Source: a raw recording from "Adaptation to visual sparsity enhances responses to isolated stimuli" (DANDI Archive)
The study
The authors use two-photon microscopy to image genetically targeted motion-vision neurons in the optic lobe of living, head-fixed Drosophila viewing light and dark patterns. They ask whether and how these neurons adapt to stimulus sparsity, that is, whether contrast changes are rare and isolated or dense.

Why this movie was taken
It is one of many recordings across ON (brightening) and OFF (darkening) pathway cell types, not chosen for what it shows. It images Tm1, OFF-pathway medulla cells, in a female aged 2-7 days (w+; R41G07AD/UAS-GC6f; R74G01DBD/+). GCaMP6f brightens as calcium rises. Top: background-subtracted fluorescence, fixed contrast. Bottom: difference from each pixel's clip median (grey none, white brighter, black dimmer). One optical plane; first minute (0-59.69 s) of a 15 min recording; 195 frames, each averaging 4 raw frames, about 0.31 s apart at the stated 13 frames/s (the file also carries a conflicting rate of 3). Stimulus identity and times, and scale, are not recorded. Both panels are smoothed. Alignment jumps were undone in 9 raw frames; remaining whole-image jumps are not neural activity. Speckle is photon noise, paired black and white edges may be tissue motion, faint stripes stray stimulus light. Bleaching was not corrected. The picture may be rotated or mirrored.

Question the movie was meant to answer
Does Tm1 calcium change during the visual stimulation experiment, and if so where, when and in which direction?

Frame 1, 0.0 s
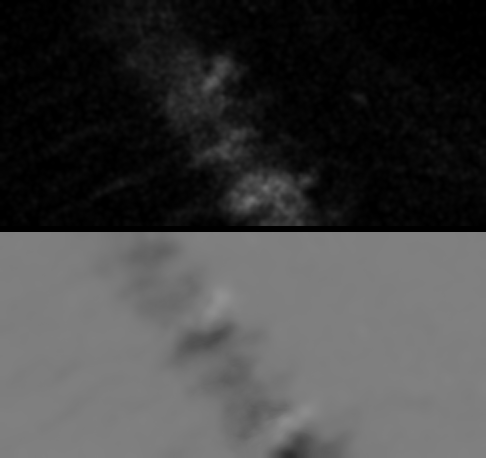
Tm1 neurons repeat once per column across the fly's optic lobe, so each one reports on a small patch of visual space. From other work, Tm1 collects input in the medulla, largely from the lamina neuron L2 and mostly through acetylcholine. It depolarises when its patch darkens and sends an axon to the lobula, where it excites the direction-selective T5 cells. Depolarisation opens voltage-gated calcium channels, and the calcium that enters makes GCaMP6f brighter. The experiment probes whether this OFF signal changes in size with how rare or crowded contrast changes are.

Here the labelled arbors form an oblique, patchy band, as expected where neighbouring columnar neurites line up in one layer. Faint thin fibres approach it from one side and are probably axons. The band could be the lobula terminal layer, but the frame alone cannot settle which neuropil this is.

Calcium is uneven along the band. Most of the arbors sit below their own median for the minute, while two narrow patches, one in the upper part and one near the lower end, sit above theirs. Different columns may therefore be in different states, although the bright patches lie next to dark ones, so slight tissue displacement could contribute. With no stimulus record, I cannot say whether these differences are visually driven.

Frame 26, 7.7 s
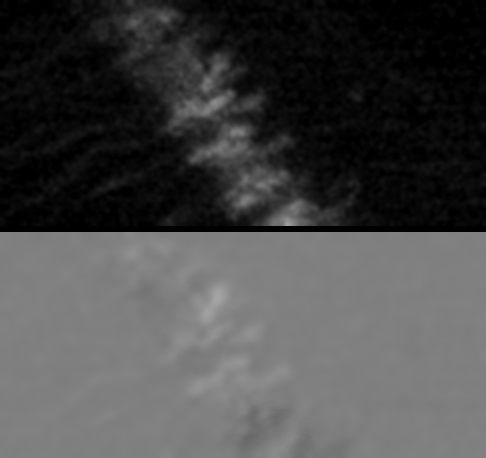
Tm1 calcium probably rises soon after the display lights up, and again at 7.4 s. Stray stimulus light is absent from the first frames and appears at 3.7 s, so visual stimulation probably begins then. The arbors are dim at 4.0 s and gain half or more of their brightness by 4.3 s. However, up to 3.7 s the layer looks diffuse and shifts sideways, which fits the brain moving and carrying different tissue into the optical plane, so part of that step may be tissue settling back. The low signal at 0.0 s need not mean low calcium, as my first note implied.

The layer then separates into a row of discrete, slanted clumps, probably single-column arbors or small groups of them. They keep nearly the same outlines while they dim to about 7 s and recover. At 7.4 s the lowest arbor doubles and its neighbour gains about 60% within one 0.31 s step, which is fast enough for GCaMP6f after sudden calcium entry, perhaps from a pattern darkening several columns. Small focus changes could add to it. By 7.7 s the upper and middle arbors are at or above their medians while those near the lower end stay below, so any calcium rise is not uniform across columns.

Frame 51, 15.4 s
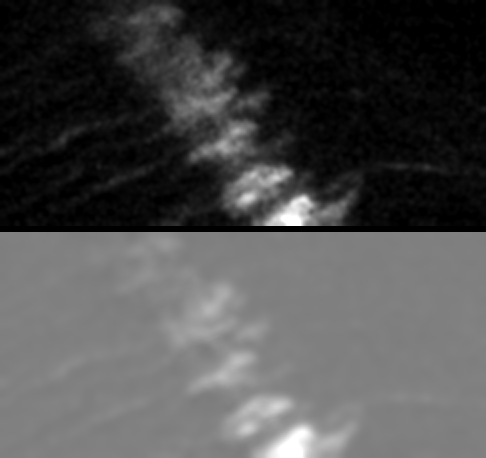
Calcium in the Tm1 arbors falls column by column, then rises across much of the layer. The middle arbor fades first, nearly vanishing by 10.2 s while the arbors on either side stay visible and the one at the lower end brightens. By 11.7 to 12.9 s most of the layer is below its median. Signal returns along much of the band at 14.2 s, and by 15.4 s the lower arbors are the brightest, although they were partly below median at 7.7 s.

The arbors largely keep their places, and neighbours change at different times, which favours column-specific calcium over whole-tissue movement. The sharper outlines at 15.4 s mean a focus change could add to the rise. Some thin, probably axonal fibres also brighten, consistent with calcium rising beyond the arbors.

Probably many columns were depolarised at about the same time, as darkening over their patches would do, with local differences in input strength. Without stimulus times, this remains a guess.

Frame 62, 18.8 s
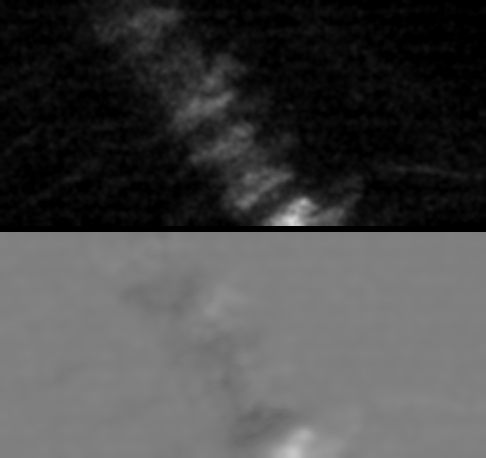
Tm1 calcium stays high across much of the layer until about 17.2 s, then falls in most arbors within roughly 1.5 s. From other work, GCaMP6f fluorescence decays over hundreds of milliseconds, so about three seconds of elevation since 14.2 s suggests sustained or repeated calcium entry rather than one brief pulse. A middle arbor brightens further at 17.2 s. By 18.8 s the middle arbors are near or below their medians and the neighbour of the lowest arbor is clearly below, while the lowest arbor has dimmed but remains above.

The decline is not uniform: at 18.2 s the arbor at the upper end brightens briefly as the lower ones fade, so columns still vary separately. The arbors keep their positions, which argues against sideways movement, but the thin fibres also fade, so a focus change could contribute to the late drop. Probably OFF excitation is weakening as pumps and exchangers clear calcium; brightening over these columns' patches could do this.

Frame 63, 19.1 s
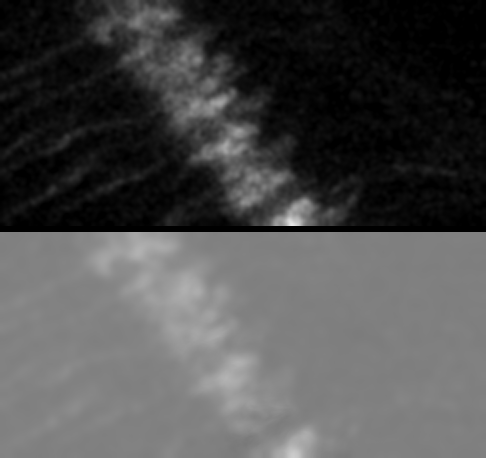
Most Tm1 arbors brighten together within one 0.31 s step, from near or below their medians to above them, from the upper end down to the neighbour of the lowest arbor. In other work GCaMP6f rises within about 100 ms, so a shared burst of calcium entry is fast enough to explain this. Near-simultaneous darkening over many columns could drive it, probably through L2. The thin, probably axonal fibres approaching the layer also brighten, as expected if depolarisation spreads along the neurites.

The lowest arbor does not join in: it stays bright but narrows slightly, so its column may already have been active. The arbors also change from soft slanted streaks to a finer, fuller texture, and fibres reappear sharply, so better focus may account for part of the rise. Yet the layer hardly moves sideways, and Tm1 cells in another fly filmed the same way jump at the same delay, about 15.4 s after stray stimulus light first appears. That agreement favours a visual event shared by many columns over a chance focus change.

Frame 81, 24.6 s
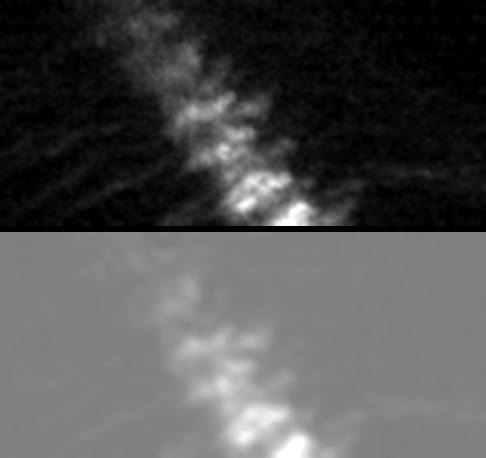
Tm1 calcium rises and falls repeatedly across the layer, with the largest swings in the lower columns. The lowest arbor and its neighbour brighten by 20.0 s, most arbors dim at 20.9 s, and the lower ones are strongly above their medians again by 21.8 s. The neighbour fades once more at 23.7 s while the lowest arbor stays bright, then recovers by 24.6 s.

At 20.9 s the neighbour keeps its outline and internal texture as it dims, which favours falling calcium over lost focus; the dip at 23.7 s is blurrier and less secure. By 24.6 s the upper end has dropped to about its median while the lower and middle arbors are high, so the change is not one shared gain in brightness, although a tilt of the tissue could contribute.

Probably successive dark and light contrasts over these columns drive renewed calcium entry between periods of clearance, with the lower columns receiving stronger or more frequent OFF input. Without stimulus times, spontaneous activity remains possible.

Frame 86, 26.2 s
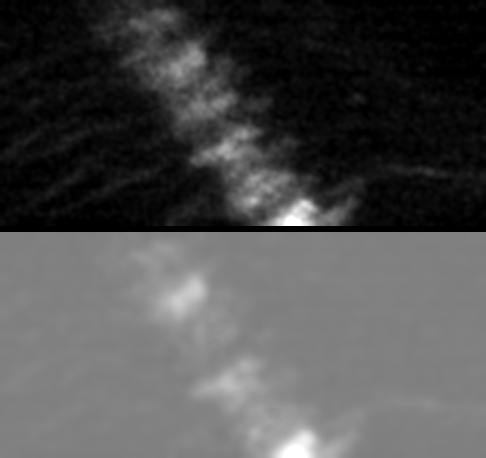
Calcium now moves in opposite directions in different Tm1 columns. The neighbour of the lowest arbor loses signal in steps over about 1.5 s, with its largest early drop by 24.9 s, and ends only slightly above its median. The upper of the two middle arbors also declines almost to its median, whereas an arbor nearer the upper end climbs well above its own by 25.5 s and stays there. The lower middle arbor dips at 25.2 s and partly recovers, and the lowest stays strongly elevated.

The neighbour keeps its outline as it fades, and arbors on either side do not fade with it. This favours column-specific calcium over bleaching or a uniform focus change, though a tilt could still contribute. The decline is slower than GCaMP6f decay alone would typically be, so calcium entry probably tapers rather than stopping at once. Different light and dark histories at each column's patch could explain this. The split between the lowest arbor and its neighbour weakens my suggestion that the lower columns share stronger OFF input.

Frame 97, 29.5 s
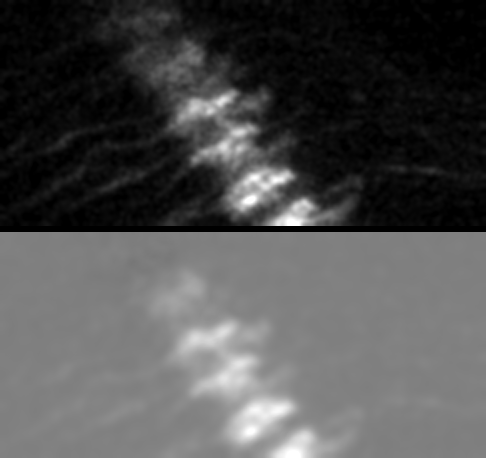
Calcium rises in the middle Tm1 columns while it falls in the arbor nearer the upper end, reversing their earlier balance. That upper arbor loses about half of its excess by 26.8 s and most of it by 27.7 s, rebounds at 28.3 s, then stays only modestly above its median. The upper middle arbor climbs from near its median to a peak around 28.3 s, then eases. The neighbour of the lowest arbor rises by 27.7 s, dips, then jumps between 28.9 and 29.5 s to its highest level of the interval, while the lowest arbor declines slightly.

The last jump occurs within a stable outline as the upper middle arbor dims, which favours separate calcium entry in each column. Probably darkening reaches different visual patches at different times. However, sharper arbors and fibres suggest better focus adds to the general rise.

Some fibres now run visibly into the arbors, supporting their identity as Tm1 neurites, probably axons.

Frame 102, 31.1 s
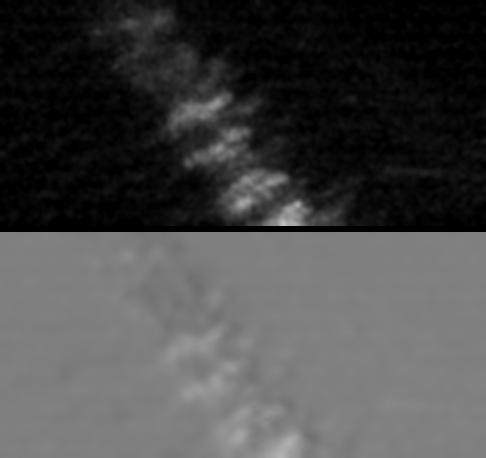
Calcium falls across most of the Tm1 layer over about 1.5 s, but columns start at different times. The two middle arbors dim first, by 30.2 s, while the lowest arbor and its neighbour stay strongly elevated until 30.5 s. The lower middle arbor partly recovers at 30.5 to 30.8 s as that neighbour begins to fade. By 31.1 s all four have dimmed but remain above their medians, and the arbor nearer the upper end has slipped to about its median or just below.

The neighbour keeps its fine internal texture as it dims, which favours calcium clearance over blurring, and the staggered onset again suggests separate inputs. Probably OFF excitation is ending at these patches, by brightening or by decay of the response after darkening.

The last step is less secure: the axon-like fibres almost vanish and the layer shifts slightly sideways, so tissue movement may exaggerate the shared drop. The extreme upper end brightens slightly instead, which a tilt could also produce.

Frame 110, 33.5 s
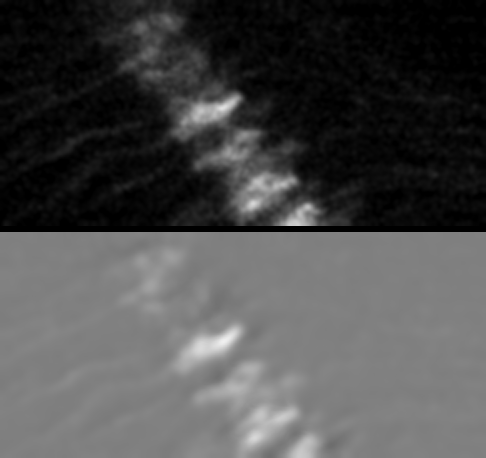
Calcium finishes falling by 31.4 s, then surges in the four lower Tm1 columns within one 0.31 s step. At 31.4 s the neighbour of the lowest arbor is slightly below its median and the lowest arbor sits near its own. At 31.7 s both nearly double, the lower middle arbor gains about half and the upper middle about a quarter, while the upper end does not join. The arbors keep their texture through the step, which favours calcium entry over focus. It comes 28.0 s after stray stimulus light first appeared, and Tm1 cells in another fly brighten at the same delay, so a shared visual darkening is the likely cause.

All four fade by 32.3 s, the upper middle soonest. That arbor then climbs to become the most elevated at 33.5 s, while the lower middle stays only modestly raised. The extreme upper end also brightens from about 33.2 s. The fibres become clearer at 31.4 s as the lower arbors dim, which focus loss would not readily produce, so the fall at 31.1 s was probably more clearance than I allowed. The layer shifts sideways near 33 s, making smaller differences insecure.

Probably one event excites several columns together, and a later, more local darkening excites the upper middle column most.

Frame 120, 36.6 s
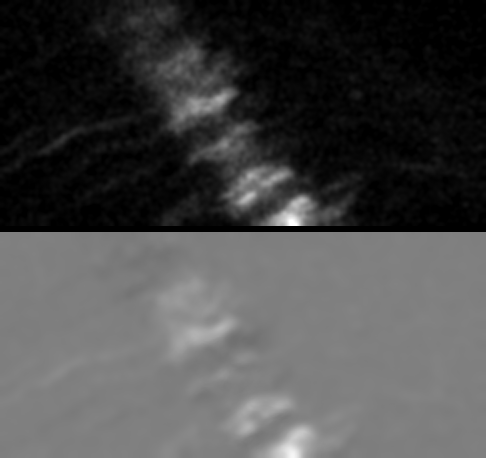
Calcium in the two lowest Tm1 columns falls and returns at different times, while the upper middle column declines more gradually. The neighbour of the lowest arbor drops almost to its median by 34.2 s while the lowest arbor stays bright. The lowest then fades to around or below its median by 35.7 s. The neighbour rebounds sharply at 36.0 s, the lowest follows at 36.3 s and is still the brightest arbor at 36.6 s, as the neighbour eases and the lower middle arbor falls almost to its median.

Sharper focus probably helps the rebound at 36.0 s, but the middle arbors barely brighten, which favours renewed calcium entry in the neighbour. The lowest arbor's rise is less secure, because an upward tissue shift brings more of it into view.

Probably darkening reaches these visual patches separately. The neighbour leads the lowest by only about 0.3 s, and the middle arbors do not follow in sequence, so this does not establish an edge travelling across the columns.

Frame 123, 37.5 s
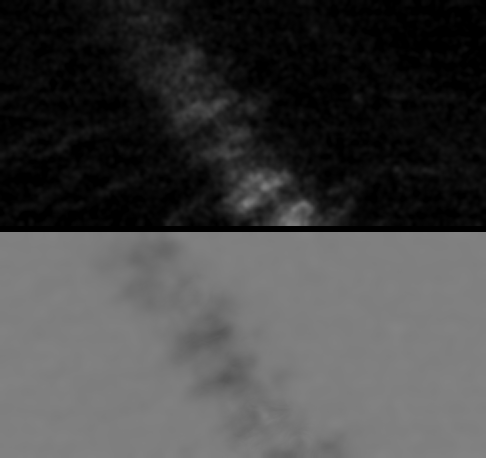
Calcium falls across nearly the whole Tm1 layer within about 0.9 s, a pace compatible with GCaMP6f decay after calcium entry stops or weakens. The upper middle arbor drops to about its median and the lower middle slightly below by 36.9 s. The neighbour of the lowest gives up little by then and the lowest holds almost steady; both drop only from 37.2 s. By 37.5 s both middle arbors are clearly below their medians and the two lowest are near or slightly below theirs.

The delay in the lower two arbors argues against a uniform focus loss. The lowest arbor's upper edge stays nearly in place as it dims, so little of its fall comes from leaving the view. However, the arbors soften at 36.9 s and the main axon-like fibre fades as others show more clearly, so a focus shift probably exaggerates the shared drop.

Probably OFF excitation ends over many visual patches at nearly the same time, by brightening or by response decay, and calcium is then cleared. Stimulus times would be needed to tell these apart.

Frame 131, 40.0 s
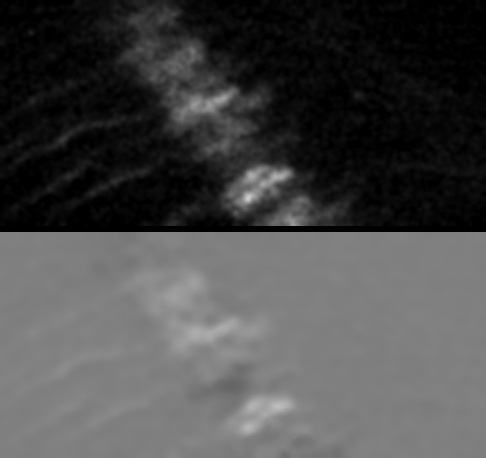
Calcium returns to some Tm1 columns while others stay low, ending the shared trough. The upper middle arbor recovers first, reaching about its median by 38.8 s, as the neighbour of the lowest sinks to its dimmest. That neighbour then climbs from clearly below its median at 39.1 s to about a third above it at 39.4 s and stays high. The upper middle arbor dips at 39.1 s and rises again, and the arbor nearer the upper end joins by 40.0 s. The lower middle arbor regains its median at 39.4 to 39.7 s but slips below it again, and the lowest remains near or below its own.

The neighbour's jump after 39.1 s keeps its outline and internal texture, which favours renewed calcium entry, although the lowest arbor also gains in that step as the tissue settles back. The neighbour's earlier dip is less secure: its texture blurs at 38.5 to 38.8 s even as fibres show at 38.8 s, so a different tissue depth may be in view.

Probably darkening again reaches only some visual patches. The recoveries follow no consistent order along the layer, so they give little support to a travelling edge.

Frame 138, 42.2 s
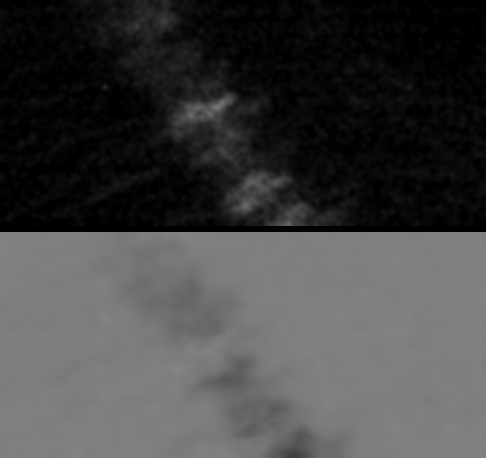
Calcium spreads briefly into the lower Tm1 columns, then falls across most of the layer at staggered times. The lower middle arbor, below its median at 40.0 s, rises well above it by 40.6 s as the lowest also brightens and the arbor nearer the upper end fades. The lower middle is below its median again by 41.2 s, while the lowest stays elevated and fades by 41.8 s. The neighbour of the lowest declines more gradually and drops below its median only at 42.2 s, when the upper middle arbor remains near its own.

These opposite changes favour separate calcium entry, although sharper detail at 40.6 s may enlarge the lower middle's rise. The lowest arbor's fall is less secure because the layer shifts slightly downward and carries part of it out of view. The fibres also nearly vanish by 42.2 s, so lost focus may deepen the final trough.

Probably brief darkening excited the lower middle column while longer OFF responses ended elsewhere, letting calcium clear.

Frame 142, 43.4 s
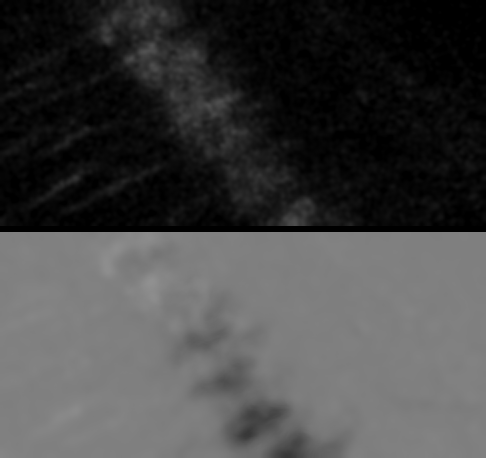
Calcium stays low in the lower Tm1 columns while the upper middle column gives a last small rise and then joins the trough. The neighbour of the lowest arbor loses much of its remaining signal by 42.5 s and stays clearly below its median. The upper middle arbor brightens slightly to about its own median by 42.8 s, dims sharply at 43.1 s and ends below it. This staggered loss again fits separate OFF inputs ending, with calcium then cleared from each column.

The loss up to 42.8 s is the more secure part, because the upper middle arbor stays distinct beside its dim neighbours. At 43.4 s the axon-like fibres reappear sharply, yet the arbors lose their separate clumps and the layer becomes nearly even, so a different tissue depth is probably in view. Brightness in that last frame, including the rise near the upper end, therefore says little about calcium. Probably few of these columns are strongly excited just before it, as after brightening or response decay; stimulus times would be needed to decide.

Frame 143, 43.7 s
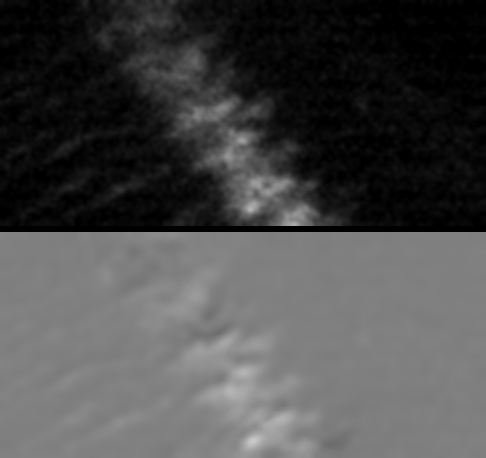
Calcium probably surges in the lower middle Tm1 column and the neighbour of the lowest within one 0.31 s step, ending the shared trough. Both go from clearly below their medians to about 30 to 45% above them. The upper middle arbor only returns to about its median. The lowest arbor rises slightly above its own, less securely because it is cut off at the edge of the view. GCaMP6f can rise this fast, so near-simultaneous darkening over several visual patches, relayed largely through L2, could drive it.

The extreme upper end does not brighten, so this is not one shared gain in brightness, although a tilt could produce such a split. The axon-like fibres grow fainter and less sharp as the arbors brighten, which argues against a simple gain in focus. The layer does shift and the arbors regain their discrete clumps, so tissue returning from a different depth must exaggerate the jump. Even so, Tm1 cells in another fly brighten at the same delay, 40.0 s after stray stimulus light first appears, which supports a real, visually timed rise.

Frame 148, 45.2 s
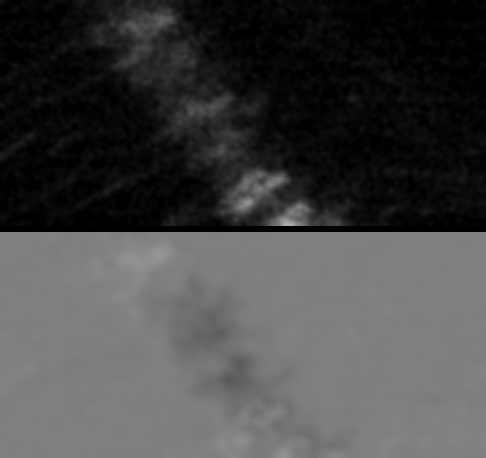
Calcium falls in the middle Tm1 columns while the two lowest columns rise again, then weaken later. The surge at 43.7 s partly reverses by 44.0 s in the middle arbors and the neighbour of the lowest. The neighbour and the lowest arbor then climb to a peak at 44.6 s, while the middle arbors recover only modestly. Both middle arbors fade from 44.9 s and end clearly below their medians, but the lower two are still high at 44.9 s and only back at about theirs by 45.2 s.

The neighbour keeps its sharp internal texture through this peak and decline, and the middle arbors fade in place beside it, which favours calcium clearance over a general loss of focus. The axon-like fibres also weaken by 45.2 s, so a small depth change may add to the drop.

Probably OFF excitation ends sooner at the middle columns' visual patches and is renewed at the lower ones. The extreme upper end stays above its median, though the tilt raised earlier could contribute.

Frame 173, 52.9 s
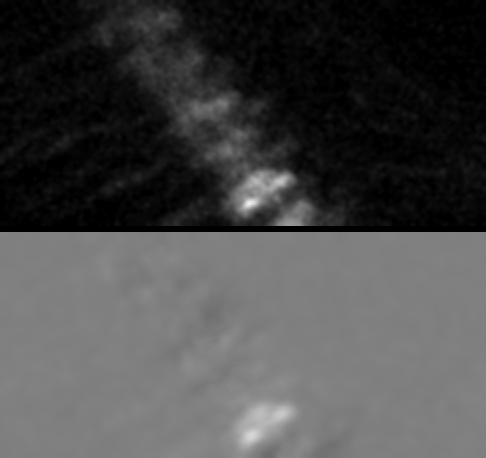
Calcium passes through a deep shared trough, then surges in the two lowest Tm1 columns at the end of the interval. The lowest arbor falls well below its median by 46.5 s, and the lower middle leads a brief rise at 46.8 s. The neighbour of the lowest drops by 47.7 s, and by 48.6 s the middle and lower arbors hold only 20 to 30% of their median signal. The layer shifts sideways and the fibres fade then, so lost focus deepens this trough. The two lowest recover in one step at 48.9 s while the fibres are still faint, and Tm1 in another fly brightens at nearly the same delay after stray stimulus light appears, so renewed calcium entry is likely. Clearer fibres at 49.2 s suggest that focus adds to the later recovery. A shallower trough follows at 51.1 s.

From 51.7 to 52.3 s the neighbour and the lowest arbor rise together to well above their medians. The lowest then falls back to its median by 52.9 s while the neighbour climbs further, keeping its outline and internal texture. The middle arbors only return to about their medians, and the axon-like fibres do not sharpen. This split makes column-specific calcium entry more likely than a focus change. Probably darkening lasts longer at the neighbour's visual patch, though spontaneous activity cannot be excluded.

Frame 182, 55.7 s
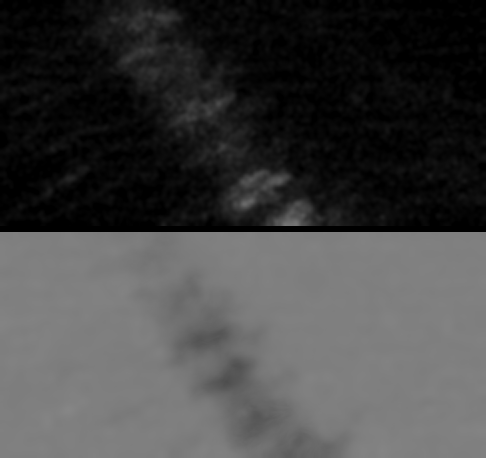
Calcium rises in both middle Tm1 columns and the arbor nearer the upper end, joining the already active neighbour of the lowest, then falls column by column. The neighbour itself climbs to a peak at 53.2 s, when the arbor nearer the upper end begins to rise. All three others are well above their medians by 53.5 s, and the lower middle one peaks at about 53.8 s. By 54.8 s it has dropped slightly below its median and the upper arbor has also faded, while the upper middle arbor and the neighbour stay elevated. The upper middle follows by 55.4 s and the neighbour by 55.7 s. The lowest arbor is clearly low at 54.2 s, while the others are high.

The staggered decline favours separate inputs ending and calcium being cleared. At 55.7 s the neighbour keeps its fine texture and one axon-like fibre is clearer, so lost focus alone is unlikely. Small tissue shifts leave the lowest arbor's changes insecure.

Probably darkening reached the neighbour's visual patch first and several others about a second later. The middle columns rise together rather than in sequence, so this gives little support for a travelling edge.

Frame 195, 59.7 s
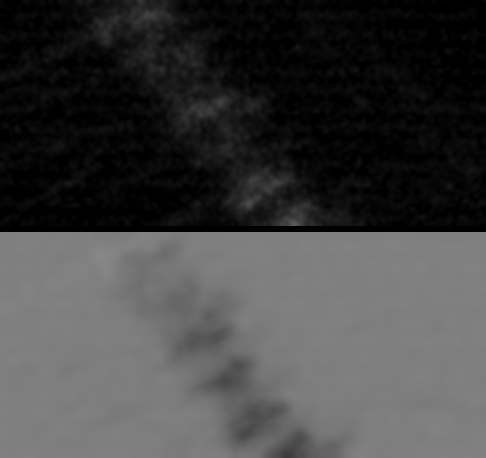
Calcium surges in several Tm1 columns in one 0.31 s step, changes in turn in the others, then falls across the layer. At 56.0 s both middle arbors climb from far below their medians to slightly above them, and the arbor nearer the upper end and the neighbour of the lowest recover nearly to theirs. The fibres brighten too, so focus may add, but Tm1 cells in another fly brighten at the same delay after stray stimulus light appears. By 56.3 s the lowest arbor rises far above its median. The middle arbors dim by 56.9 s, although the fibres are clear, then exceed their medians by 57.5 s as the neighbour falls well below. These opposite changes favour separate calcium entry, although the neighbour's blurred texture suggests that depth also changes.

By 58.5 s all these arbors are below their medians, the lower two most strongly; at 59.7 s those two recover slightly. The fall fits OFF excitation ending and calcium being cleared, but fainter fibres and softer arbors suggest lost focus deepens it. Bleaching is too gradual to explain so abrupt a drop.

Over the minute, Tm1 calcium probably rises and falls repeatedly, sometimes together and often column by column. Several shared rises are about 6 s, or a multiple of it, apart and recur at the same delays in another fly. This supports visual drive, but the patterns shown are unknown and adaptation cannot be judged.

